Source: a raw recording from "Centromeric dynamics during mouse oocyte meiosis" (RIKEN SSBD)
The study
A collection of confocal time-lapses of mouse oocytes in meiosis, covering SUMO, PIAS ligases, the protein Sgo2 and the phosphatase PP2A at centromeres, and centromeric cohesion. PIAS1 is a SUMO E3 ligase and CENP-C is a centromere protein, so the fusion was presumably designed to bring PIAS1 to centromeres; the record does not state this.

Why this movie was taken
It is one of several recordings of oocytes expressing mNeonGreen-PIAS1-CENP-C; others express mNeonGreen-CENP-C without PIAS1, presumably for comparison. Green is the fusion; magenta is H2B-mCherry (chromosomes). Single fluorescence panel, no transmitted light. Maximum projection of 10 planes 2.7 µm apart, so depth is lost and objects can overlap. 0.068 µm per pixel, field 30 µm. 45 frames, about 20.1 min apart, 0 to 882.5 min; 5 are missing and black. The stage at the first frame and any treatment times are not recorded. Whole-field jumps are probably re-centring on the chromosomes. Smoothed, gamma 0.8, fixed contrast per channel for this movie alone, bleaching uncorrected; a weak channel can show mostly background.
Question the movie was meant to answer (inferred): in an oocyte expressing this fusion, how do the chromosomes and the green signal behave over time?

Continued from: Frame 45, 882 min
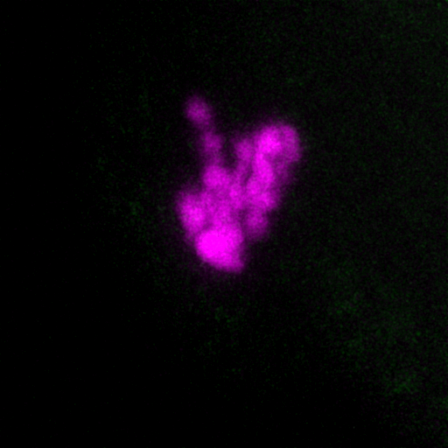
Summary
A mouse oocyte divides its chromosomes by condensing 20 bivalents, attaching their kinetochores to a spindle, and cutting arm cohesin so that homologues part. At 0 min, this oocyte had decondensed chromatin, clustered centromeres carrying the fusion, and a diffuse nuclear pool of it, consistent with prophase I. By 20 min that pool had dispersed, so the nuclear envelope had probably broken down, and by 40–60 min the bivalents had condensed and the clusters had split into more than 20 foci. From 100 to 140 min, the bivalents spread around a chromosome-poor interior, many with centromeres inward and arms outward, probably over an unlabelled microtubule ball. By 281 min many shared an axis, which suggests spindle bipolarisation, but they kept reshuffling without a clear plate until 441 min, and one bivalent strayed off the group from 301 to 381 min. The oocyte's edge came within about 4–6 µm of the chromosomes from 401 min, so the spindle probably reached the cortex. Anaphase I began between 441 and 461 min: small bodies replaced the bivalents, and by 481 min half the chromatin had left the imaged volume. The egg's set clumped and then scattered (501–562 min). From 582 min the view moved to a dense set in a small, dimmer cell, probably the first polar body, which stayed condensed and was nearly still from 682 to 882 min.

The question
The movie answers this partly. The chromosomes condensed (20–60 min), oriented along a shared axis without clear alignment (281–441 min), segregated as homologues (441–481 min), and one set probably entered the first polar body. An end-on view could have hidden a plate just before anaphase. What the egg's chromosomes did in meiosis II was not recorded, because they left the field after 582 min. The fusion marked centromeres clearly at 0 min and bivalent tips at 140 min; its foci were faint by 361 min, near the noise at 481 min, weak patches on egg dyads at 562 min, and absent from the polar-body set at 882 min. In three oocytes expressing CENP-C without PIAS1, foci stayed much brighter relative to their start, so bleaching alone is unlikely to explain the loss, although imaging settings are not recorded. Neither SUMO activity nor sister cohesion is visible, and a handful of oocytes cannot show what PIAS1 does.

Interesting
1. Many bivalents shared an axis but stayed staggered along it (321–381 min), and the set was still about 13–15 µm deep at 401–441 min, against about 8–11 µm at similar times in two CENP-C-only oocytes. Poleward and arm-pushing forces may be unbalanced, or attachments unstable. I am fairly sure of the staggering, but not of the cause; tilt also inflates or hides depth. Labelled microtubules, cold-stable fibre assays and more CENP-C-only oocytes would test it.

2. Small in-line bodies appeared at 361–381 min, some with outward-facing foci, while most bivalents were intact. They could be homologues that separated early, as bivalents do in aged mouse oocytes (PMC4507009). Confidence is low, because they were not recognisable at 401 min. Finer z-sections with Rec8 staining, or chromosome spreads, would tell.

3. The fusion faded from centromeres roughly tenfold between 40 and 560 min, and strongly in two other oocytes with the same fusion, while its cytoplasmic haze did not fall before 540 min. PIAS1-linked SUMO transfer could promote removal of the fusion or of its binding sites, or the fusion may simply bind more weakly. I am fairly sure of the fading, but not of the mechanism. A catalytically dead PIAS1 fusion, matched laser settings and staining for endogenous CENP-C would test it.

